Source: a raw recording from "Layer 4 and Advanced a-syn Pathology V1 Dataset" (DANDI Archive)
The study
Alpha-synuclein preformed fibrils, which seed Lewy-like aggregates, were injected into mouse primary visual cortex (V1), and neuronal calcium was imaged there in vivo, in layer 4 at 3-6 months and in another mouse line at an advanced stage.

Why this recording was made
It is one of many runs, with and without visual stimulation. This is a spontaneous activity run in live Scnn1a-Cre:GCaMP8s mouse 1780, 3 months after injection, 300 µm deep in V1. The file does not say whether this mouse got fibrils or was a control. Two-photon imaging shows GCaMP8s, targeted mainly to layer 4 excitatory neurons; it brightens when they fire and does not label aggregates. Left: fluorescence at fixed contrast. Right: the same field as dF/F over each pixel's 30th percentile in this clip, 0% black to +65% white; fine speckle is noise and embossed edges are motion. The clip is 150 frames over 59.6 s, from raw frames 1637-2236 of 3000 (10 Hz), 4 averaged per frame, so fast events are blurred. Frames were rigidly aligned, smoothed and downsized; bleaching is uncorrected. Scale is not recorded; orientation may be rotated or mirrored. The excerpt was not chosen for its content.

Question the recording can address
What spontaneous calcium activity, if any, occurs in this field, where, and how is it distributed over time?

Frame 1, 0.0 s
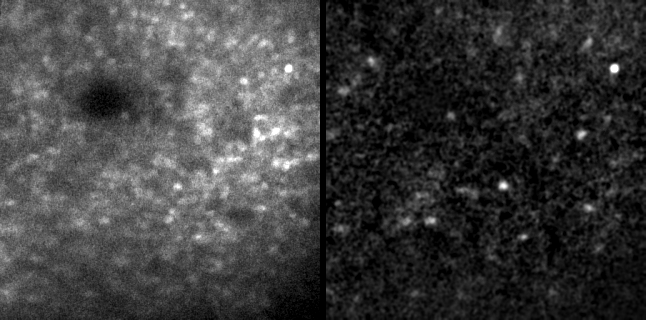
Layer 4 excitatory neurons of visual cortex receive thalamic input and relay it within the local circuit, and even without a stimulus they fire through recurrent and thalamic drive that shifts with arousal. Each spike opens voltage-gated calcium channels, and the calcium that enters binds GCaMP8s, which brightens within milliseconds and fades over a few hundred milliseconds or longer after bursts. Fibril-seeded alpha-synuclein could alter this firing by disturbing synapses or excitability, but this mouse's treatment is unstated, so the run can only show which cells are active and when.

At this moment activity is sparse. Two compact round sources, one near a border and one more central, are strongly elevated, near the top of the dF/F scale and bright in raw fluorescence too, so those neurons have probably just fired bursts. A few others, scattered rather than clustered, are moderately raised, while most of the field sits near baseline. Their size and roundness suggest cell bodies, though without a scale some could be dendrites cut in cross-section. Dense, uneven resting fluorescence between them probably comes from labelled neurites and out-of-focus cells. The large dark patch lacking indicator is probably a blood vessel, or the shadow of one above. Whether the bright cells are beginning or ending their transients cannot be told from one frame.

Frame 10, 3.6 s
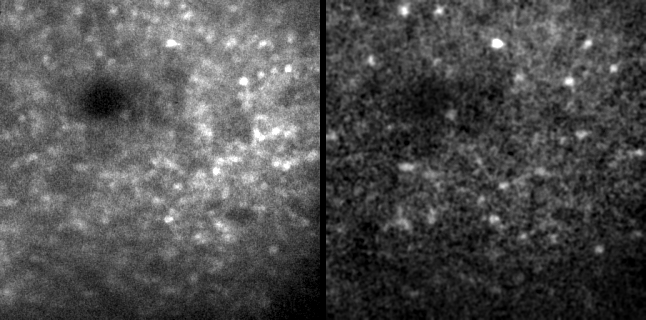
The network moves from sparse firing into a broader, partly synchronous activation. The border cell that was strongest at the start stays raised, brightens again around 2.0-2.4 s and is only beginning to fade at 3.6 s. A single brief burst should have faded sooner with GCaMP8s, so it probably kept firing, which extends the earlier single-burst reading.

From 3.2 s, several previously quiet cells brighten together, mostly on the side of the field beyond the vessel; one reaches saturation by 3.6 s. The diffuse signal between cells rises with them across the whole width of the field, by about a tenth in the deeper part and about a fifth toward the border nearest the vessel, while the vessel patch itself stays low. That unevenness argues against a simple gain change and fits shared input, thalamic or recurrent, depolarising many neurites and out-of-focus cells at once; neuropil in visual cortex is known to fluctuate coherently over hundreds of micrometres (PMC5519560, layer 2/3). A shift in arousal could cause this, but behaviour is not shown. The fine structure of the inactive tissue stays as crisp as before, so brain movement out of focus is an unlikely cause. The background also fluctuated more weakly earlier, near 1.6 s.

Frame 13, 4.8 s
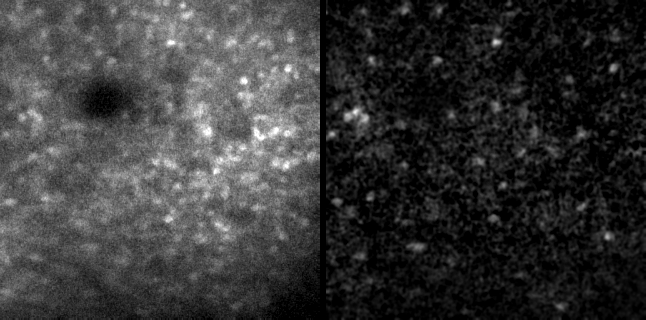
The shared activation is subsiding. As firing drops, pumps and exchangers clear calcium and GCaMP8s releases it, so the diffuse signal from neurites and out-of-focus cells falls from 3.6 s, with its clearest drop between 4.4 and 4.8 s. That background now sits near baseline on both sides of the vessel.

Individual cells do not follow one clock. The cell that reached saturation at 3.6 s stays there at 4.0 s, then fades but remains raised, consistent with a burst followed by decay. Another, deeper in the activated region, peaks at about 4.0 s and declines. As the background falls, a tight group of neighbouring sources on the opposite side of the vessel switches on at 4.8 s, having been quiet at 4.4 s. They may be neighbouring cells sharing local input, or one cell with its dendrites. Activity has therefore returned to a sparse pattern carried by partly different neurons.

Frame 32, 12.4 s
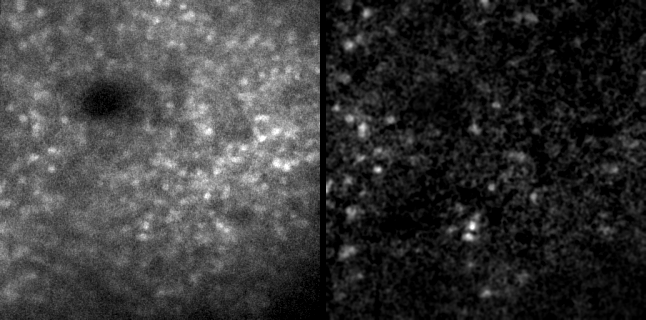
The network drops into a near-quiet period, then recruits many scattered cells without a matching shared signal. By 6.0 s both the diffuse signal and most cells are near baseline, consistent with shared drive having withdrawn; the tight group active at 4.8 s is already weak and fades further by 7.2 s.

From about 7.2-8.4 s, scattered neurons on the vessel's side of the field rise, and several remain raised at 12.4 s. The number of raised sources grows from two or three at 6.0 s to nearly twenty at 9.2-9.6 s. Deeper in the field, one source in a small cluster rises from 7.6 s and saturates at 9.2 s, with a neighbour joining at 9.6 s. It dims without returning to baseline and peaks again at 12.0 s, now beside a different adjacent source. GCaMP8s decay alone should not last that long, so repeated firing is likely. At 10.0 s the background is low while this pair is still bright, so local firing can separate from the shared signal. The tight group partly brightens again by 11.2 s, which favours recurring local input, though its members vary.

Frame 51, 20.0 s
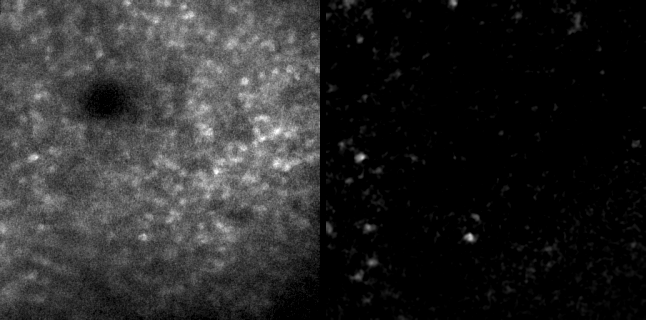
The network keeps its sparse regime: single neurons and small groups take turns firing, and the shared signal returns only in brief, weaker waves. The diffuse fluorescence falls below baseline by 13.2 s, rises at 14.4 s, most on the vessel's side, and again at 16.4 s, is gone by 17.2 s, partly returns at 19.2-19.6 s and is low at 20.0 s. These rises are weaker than the one at 3.6 s and could be brief shared input.

Cells follow their own timing. A few neighbours near the corner on the vessel's side, one of them already raised at 12.4 s, build from 14.4 s, saturate at 16.0 s and fade by 17.6 s. At 16.4-16.8 s a cell at the opposite border and the central neuron that was bright at 0.0 s fire together as the background falls; the central one decays first. The field then almost empties, from about twenty raised sources at 16.4 s to none at 18.8 s. At 20.0 s one member of the deeper pair from 12.4 s is bright again, now without its partner, while a vessel-side cell that switched on at 14.0 s is still raised. The separation suggests the pair is two cells, or partly independent processes, and that certain neurons are repeatedly recruited.

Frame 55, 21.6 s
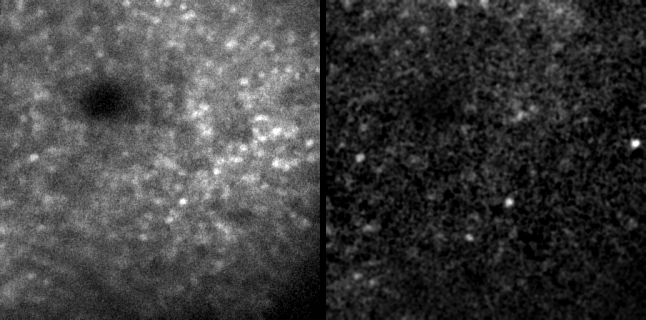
The network swings from a trough back to modest shared activation, and two neurons fire strongly as it rises. The diffuse signal is at its lowest so far at 20.4 s, then steps up by about a fifth by 20.8 s across nearly the whole field. Shared thalamic or recurrent input could do this, and the unchanged crispness of the inactive tissue makes a focus shift unlikely, although a rise this abrupt and even does not exclude a change in excitation or detection. By 21.2-21.6 s a faint patch beyond the vessel is raised above that general level, which hints at some local recruitment.

The two neurons are firmer evidence of firing. One at the far border, the cell that fired at 16.8 s, is clearly raised by 20.8 s and saturated at 21.2 s; another, deeper in the field, goes from faint to bright in the same interval. Both stay bright at 21.6 s, probably from bursts. Their near-coincidence suggests common input but does not prove it. Meanwhile the recurring deep source has faded since 20.0 s, while the one on the vessel's side persists, dimmer.

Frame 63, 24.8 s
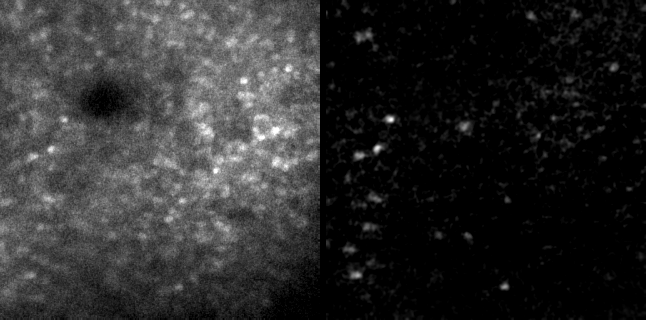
The network passes activity to new cells: the two neurons that fired together decay, and a set on the vessel's side takes over. The deep one is dimmer by 22.0 s and weak by 22.8 s, while the border one is still raised at 23.2 s, so it probably fired longer or more strongly. The recurring deep source, bright at 20.0 s and faint at 21.6 s, saturates at 22.0 s, holds to 22.8 s, then fades, a second bout within three seconds.

Between 23.6 and 24.4 s, two neurons next to the vessel switch on, along with several weaker sources near the field border and one bright cell toward the dim edge, which peaks at 24.0 s. At 24.8 s one of the vessel pair stays saturated, its companion is fading, and a nearby cell is near saturation. This staggered recruitment fits local recurrent drive or shared input reaching cells of differing excitability.

The diffuse signal falls by about an eighth between 24.4 and 24.8 s across nearly the whole field. Shared input may have withdrawn; so abrupt and even a drop could also be a gain change. The cells that stay bright against it are better evidence of real firing.

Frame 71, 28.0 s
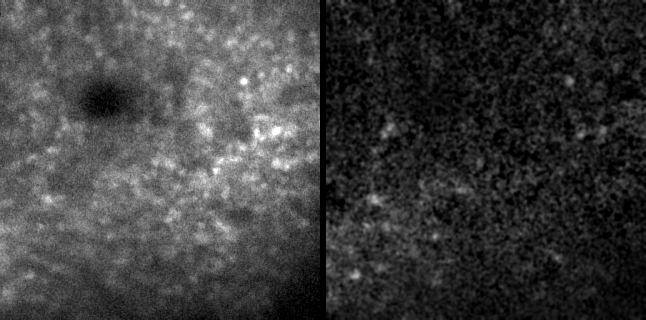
Firing passes from the vessel-side set to neurons deeper in the field. The vessel-side cells are dimmer by 25.2 s and mostly weak by 27.6 s, as expected when bursts stop and calcium is cleared. The companion neuron beside the vessel, fading at 24.8 s, brightens again at 25.6 s and stays moderately raised to about 27.2 s, longer than one short burst should last, so it probably fires repeatedly.

At 26.4 s another cell peaks alone among its neighbours, then decays. Beyond the vessel, a few sources rise by 26.4 s with the local diffuse signal, suggesting regional input. Two remain bright at 27.6 s when the background has dropped almost everywhere, so their signal is probably their own firing; both fade by 28.0 s.

The background then rises again, most in the corner on the vessel's side, where two sources brighten. Local recruitment is possible, but the softened cell outlines at 28.0 s make focus or tissue movement at least as plausible here.

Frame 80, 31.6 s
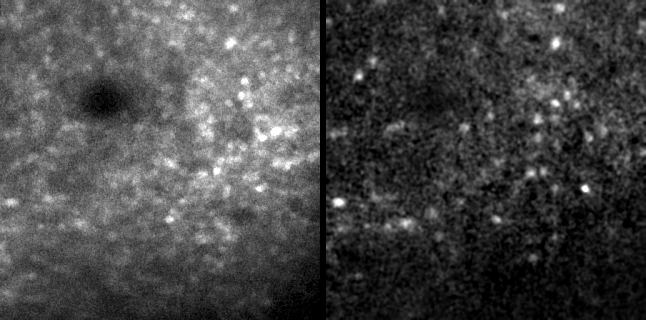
The network builds from a trough into another broad activation, with more sources raised at once, about 23, than at any time so far. The diffuse signal that rose at 28.0 s has halved by 28.8 s and by 29.2 s is nearly gone from the deeper half of the field, and the corner sources on the vessel's side fade.

Individual neurons then switch on before the background recovers. One near the vessel brightens at 29.2 s; a border cell on the same side appears at 29.6 s, saturates by 30.0-30.4 s and stays bright, so it is probably firing repeatedly. A short row of vessel-side sources near it rises over the same interval. Beyond the vessel, one neuron climbs from 29.6 s and another from 30.0 s, both strong by 31.2 s.

The diffuse signal jumps at 30.8 s, and from then to 31.6 s a group of cells beyond the vessel brightens with a local haze, while the vessel stays low. Some were already faintly raised at 29.6-30.4 s against a dark background, which favours growing local recruitment, perhaps recurrent or thalamic. The tissue is slightly soft at 29.2-30.0 s but crisp again by 31.2 s, so movement may colour the start of this build-up but not its peak.

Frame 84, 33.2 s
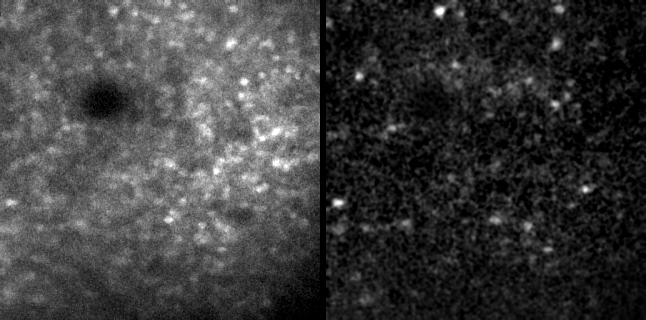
The broad activation breaks up in two steps and leaves a smaller set of persistently active neurons. The haze around the group beyond the vessel falls sharply at 32.0 s, but several of its members still stand out or peak in that frame and fade only by 32.4 s, as expected if shared drive withdrew first and cell calcium was cleared after. A second, briefer diffuse rise follows, almost as strong, peaking at 32.8 s and falling at 33.2 s; one member of the group brightens again with it, perhaps from renewed firing.

The vessel-side border cell stays strongly raised throughout, now for more than three seconds, which strengthens the case for repeated firing. The two neurons beyond the vessel that were strong at 31.2 s decline more slowly and remain raised at 33.2 s, so they probably kept spiking after their neighbours stopped. Another border cell, rising at 32.4 s, saturates by 32.8 s and stays bright as the background falls at 33.2 s, which favours its own firing. A weak haze lingers over part of the earlier group, suggesting residual local activity. Fine structure does not soften during these swings, so defocus is an unlikely source of them.

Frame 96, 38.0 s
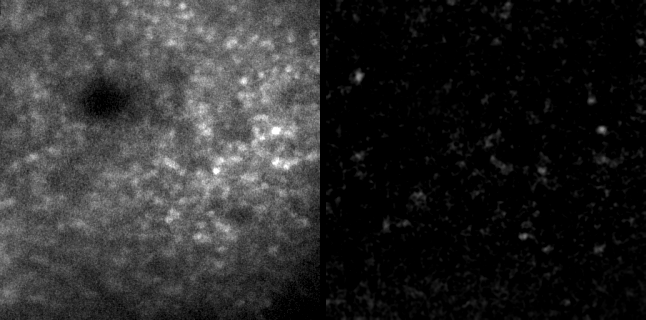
The network runs down from relay-like sparse firing into a deep trough. Both border cells bright at 33.2 s dim by 34.0-34.4 s and are faint by 34.8 s, so their long firing has ended. Others then take turns: beyond the vessel, one neuron peaks at 34.0 s and is gone by 35.6 s, when a near neighbour peaks; a third, further out, saturates at 36.4-36.8 s and fades slowly to 38.0 s. On the vessel's side, a cell that was active between 14 and 25 s fires again at 34.8 s and is faint by 36.4 s. The vessel-side neuron that switched on at 29.2 s peaks at 34.0-34.4 s and fades only around 37.6 s, some eight seconds in all, which calls for repeated spiking. It strengthens again at 38.0 s, despite the darker background.

The diffuse signal rises toward the far border at 34.0 s, falls at 34.8 s and returns more broadly at 35.6 s, perhaps reflecting waxing shared input. It then sinks to very low by 38.0 s. The fine structure of the tissue stays crisp through this decline, so withdrawn drive fits better than focus drift.

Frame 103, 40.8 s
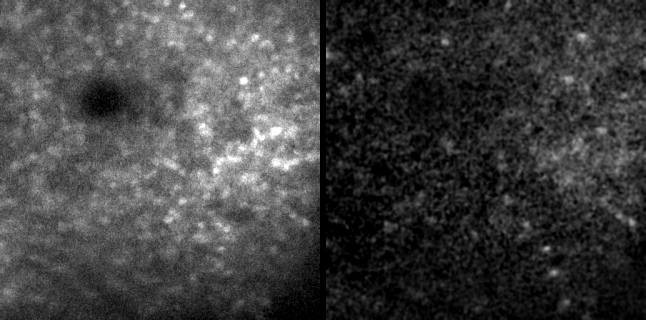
The network climbs out of its trough into a new regional activation beyond the vessel. The vessel-side neuron that was strengthening at 38.0 s peaks at 38.4-38.8 s while the background is still very low, which supports renewed firing; it is fading by 40.0 s. A neuron beyond the vessel stays moderately raised from 38.0 to 40.4 s, so it probably fires repeatedly.

Two neurons toward the dim edge switch on by 39.2 s and remain active to 40.8 s, starting before the main build-up. The diffuse signal rises briefly and broadly at 39.2 s, is confined mostly to the region beyond the vessel at 40.0 s, then spreads and strengthens. By 40.8 s that region holds a local haze, about 15% above baseline near the far border against 5% in much of the vessel's side, with several newly raised cells, and a short row of sources near the far border may be neighbouring cells or one dendrite. Growth over about a second, with no softening of the tissue's fine structure, favours recurrent or thalamic recruitment of many neurites.

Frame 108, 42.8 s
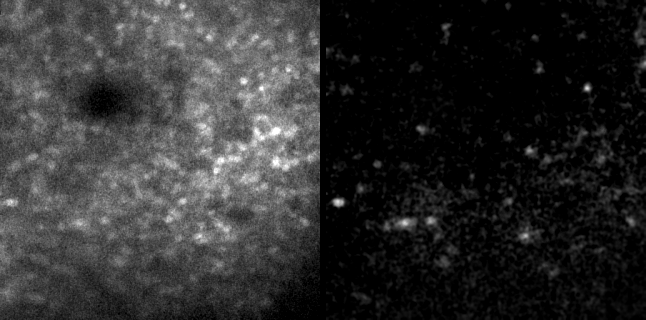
The regional activation beyond the vessel fails to spread and is joined by brief, staggered firing in scattered cells. Its haze weakens by 41.2 s but persists there to about 42.4 s, while the two neurons toward the dim edge decline, as expected if shared drive was withdrawing slowly.

At 42.0 s two previously quiet or faint neurons on the vessel's side become strongly bright together. One has dropped to weak by 42.8 s, consistent with a short burst; the border cell, the same one that fired through 29.6-34 s, stays bright, so it probably keeps firing. Nearby, the row of sources last active around 30-33 s rises faintly at 42.0 s and strengthens with a local haze by 42.4 s, suggesting repeated local recruitment, though it could be one cell's dendrite. Beyond the vessel, two other neurons peak at about 42.4 s.

By 42.8 s the diffuse signal drops by a tenth, most around the vessel and toward one border, but persists around the row and beyond it. With the tissue's fine structure unchanged, patchy withdrawal of input fits this better than a focus shift. The cells still bright against it are firmer evidence of firing.

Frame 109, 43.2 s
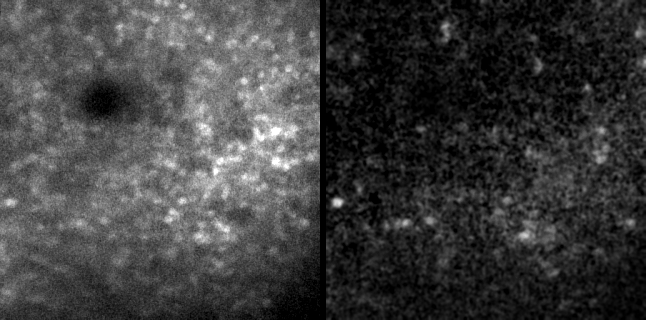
The network shifts its weak activity from the vessel-side row toward cells beyond the vessel. The row dims even as the surrounding diffuse signal rises, so its members have probably stopped or slowed firing while calcium is cleared. Three isolated sources, one near the vessel and two beyond it, also fade. The vessel-side border cell remains strongly raised, now for over a second since 42.0 s, which supports continued firing.

Beyond the vessel, a source already active at 42.8 s stays bright and gains a patch of haze beside it, while a small cluster nearer the far border becomes modestly brighter. Local recruitment of neighbouring cells or their neurites would fit, but one frame cannot show whether it will grow.

The diffuse signal recovers across much of the field within 0.4 s, least around the vessel. Renewed shared input fits, since the fine structure of the inactive tissue is as crisp before, during and after the 42.8 s dip; a brief change in excitation or detection is harder to rule out.

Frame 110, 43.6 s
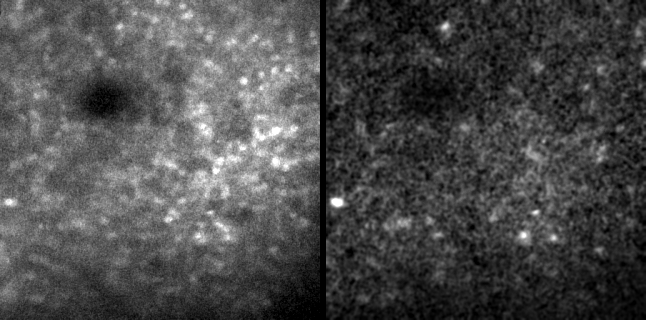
The shared signal climbs to its highest level since 3.6 s while firing stays confined to a few scattered cells, and the possible recruitment beyond the vessel does not grow. The cluster nearer the far border, modestly brighter at 43.2 s, weakens, and the haze beside the persistent source gives way to a separate compact source, with another small one appearing nearby. These could be neighbouring neurons starting to fire, or processes of one cell. The persistent source stays bright, as expected if its neuron is still spiking.

The vessel-side border cell strengthens to full saturation, about 1.6 s after it appeared, which points to renewed firing rather than slow decay. The source that flared with it at 42.0 s, near another border on the vessel's side, also brightens again, while the earlier row fades further as its calcium is cleared.

The diffuse rise covers nearly the whole field, while the vessel's core stays low. Shared input reaching neurites of many cells could cause this without bringing most cell bodies to fire; the fine structure of the inactive tissue is unchanged, which speaks against a focus shift.

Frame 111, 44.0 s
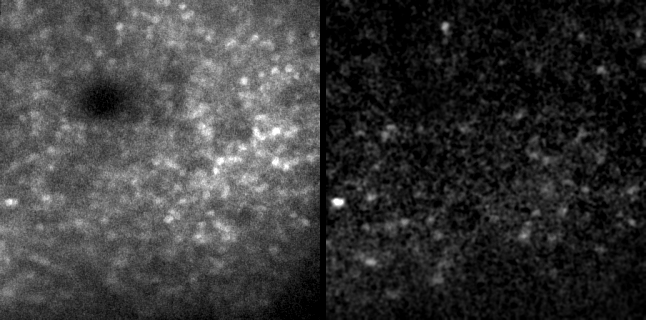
The shared signal collapses again and most recently active cells dim with it, leaving the vessel-side border cell as the one strong source. Its saturation against a dark background, two seconds after it appeared, is the clearest evidence of sustained spiking here.

Beyond the vessel, the persistent source and the two compact sources that had just appeared near it fall to weak within 0.4 s. Their neurons may have stopped firing while calcium was cleared, and the tissue around them is no softer than before, so lost focus does not explain it. The two newcomers lasted a single 0.4 s frame, so they are weak evidence of neighbouring neurons starting to fire. The source near another border on the vessel's side also dims.

The diffuse drop is deepest around the vessel and toward the border nearest it, much like that at 42.8 s. Withdrawn input is the simplest biological reading of this repeated swing, although a change in excitation or detection cannot be excluded. A small source on the vessel's side rises clearly despite the drop, so new firing there is likely.

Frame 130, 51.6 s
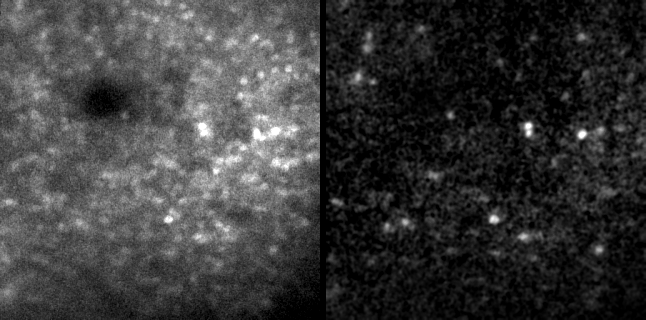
The network falls into another deep trough, then rebuilds from local groups to strong firing beyond the vessel. At 45.2 s the diffuse signal drops by about an eighth across nearly the whole field while fine structure stays crisp, so withdrawn drive is more likely than focus drift. The vessel-side border cell dims by 45.6-46.8 s without going dark, is bright again from 47.2 to about 50.4 s and faint by 51.6 s, so it probably fired a second bout.

At 47.2 s the row of vessel-side sources and a deeper neighbour brighten with a local haze, while the other half of the field stays dark, favouring local recruitment. At 49.2 s the diffuse signal rises broadly and a compact pair beyond the vessel saturates. The pair is still strong at 50.4-50.8 s, when the background has fallen and a neighbour fires, so its activity is not just the shared signal. By 51.6 s the pair has two distinct lobes, adjacent cells or a soma with a process, and the neighbour is faint, while another neuron further out and a central neuron, raised since 49.6 s, are both bright.

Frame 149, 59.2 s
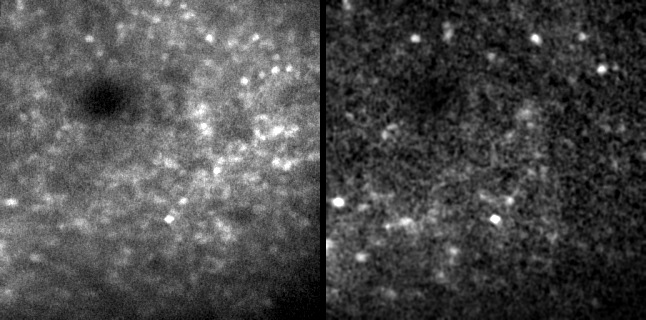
The network enters its busiest stretch: about fifteen sources are raised at once through these seconds, roughly half as many again as before, though neurons still fire in turns. The pair beyond the vessel fades by 54.0 s; one lobe brightens alone at 55.2 s, favouring two cells or partly independent processes. A neuron farther out is bright at 52.8-54.0 s, then weak.

A vessel-side border cell and a central neuron are both strong at 52.8-54.4 s, weak by 56.8 s and saturated again at 59.2 s. The border cell returns earlier, by 58.0 s, so they may share input without being locked together. Along the border nearest the vessel, three spaced neurons flare together at 52.4 s, and at 56.0-56.4 s they fire again with several more. The cell that was bright at 0.0 s rejoins nearby from 55.6 s. The band stays active at 56.8 s against a low background, supporting real co-recruitment, and several members flare again at 58.4 s.

At 59.2 s the diffuse signal rises strongly, mainly on the vessel's side and in the adjoining deeper region, with small sources appearing there. Local recruitment fits, and the tissue shows no softening that would suggest a focus shift.

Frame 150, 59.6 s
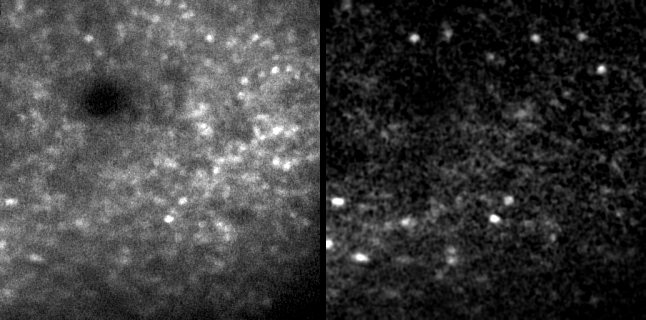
The shared signal withdraws while a handful of neurons keep firing, so the clip ends in scattered activity rather than a growing network event. The diffuse fluorescence falls across nearly the whole field within 0.4 s, and the small paired sources near the vessel fade with it. Brief shared input that did not recruit the local cells further would fit; the fine structure of the tissue does not change, so a focus shift is unlikely.

The vessel-side border cell and the central neuron stay saturated against the darker background, consistent with continued spiking or calcium not yet cleared. Two other sources near the border cell brighten to saturation despite the drop, probably from new or stronger firing in neighbouring neurons. The central neuron's neighbour also stands out more, now as a compact source in the place of the deep cell that fired at 21.2 s, while the process-like signal beside it fades. Several scattered cells near another border remain raised, some dimmer, as expected during decay.

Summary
GCaMP8s reports calcium entering layer 4 excitatory neurons when they spike; active cells brighten, then fade as calcium is cleared. Throughout this minute, firing stayed sparse and passed between scattered cells: of about 167 sources, about ten were raised at a time, and never more than 23. Activity nearly vanished at 18.8 s and was densest in the last ten seconds, averaging about 16 raised sources. The diffuse signal from neurites and out-of-focus cells swung within a second or so, with its largest rises at 3.6, 43.6 and 59.2 s and others near 31-33 s; a regional rise beyond the vessel came around 40-42 s. Many cells joined at 3.6, 31.6 and 59.2 s but few at 43.6 s, while nearly twenty were raised at 9.6 s with little diffuse signal. Shared thalamic or recurrent drive could explain the swings. The fine structure of inactive tissue stayed crisp through nearly all of them, so focus movement is unlikely except near 28-30 s. Some neurons stayed bright for seconds or returned. The vessel-side border cell was active around 29.6-34 s, strongly from 42 to 45 s, at 47-51 s, and again from about 52.8 s to the end with a dip near 57 s, probably through repeated spiking.

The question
The movie answers it partly. Spontaneous activity is clear: compact sources brighten and fade throughout the field on both sides of the vessel, many against a dark background (10.0, 16.8, 27.6, 44.0 s). It is spatially scattered, with occasional local groups such as the vessel-side row and the band along one border, and temporally staggered; the number of raised cells varies more than it would if each followed its own independent clock. More than half of the sources returned at least once. The diffuse swings follow labelled tissue, spare the vessel, differ between regions and raise haze more than fine detail, which favours neuropil over focus, stray light or a pure gain change. Similar swings occur in other recordings of this dataset, from other mice and with or without gratings, so some contribution from excitation or detection cannot be excluded. Four-frame averaging hides spike timing and fast synchrony, and the missing scale prevents firm identification of somata. In mice seeded through the striatum, somatosensory layer 2/3 neurons became more active and synchronous (PMC8643497), but without treatment status, a control or an aggregate label, this clip says nothing about alpha-synuclein's effect.

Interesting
1. The border cell fires in repeated, seconds-long bouts (30.4, 44.0, 54.4, 59.2 s) and is raised for over a third of the clip, longer than any other. It could be unusually excitable or strongly driven. I am confident that it recurs, but unsure why. Test: measure its event rate over the full 10 Hz run, across sessions and against controls, then make targeted recordings.

2. Cell firing and the diffuse signal can separate: many cells are raised at 9.6 s with a weak background, few at 43.6 s with a strong one, and several strengthen as it falls at 59.6 s. In layer 2/3, neurons are also reported to follow the coherent neuropil signal only partly (PMC5519560). I am moderately confident. Test: subtract neuropil, add a calcium-independent structural marker, and record pupil and running.

3. Neighbouring sources are sometimes active together, sometimes alone. The deep source bright at 21.2 s lies where the central neuron's neighbour appears at 59.6 s, when both are active. They are probably separate cells sharing flexible input rather than soma and process. Confidence is moderate. Test: trace them in a volume stack, then compute pairwise correlations against shuffled data.

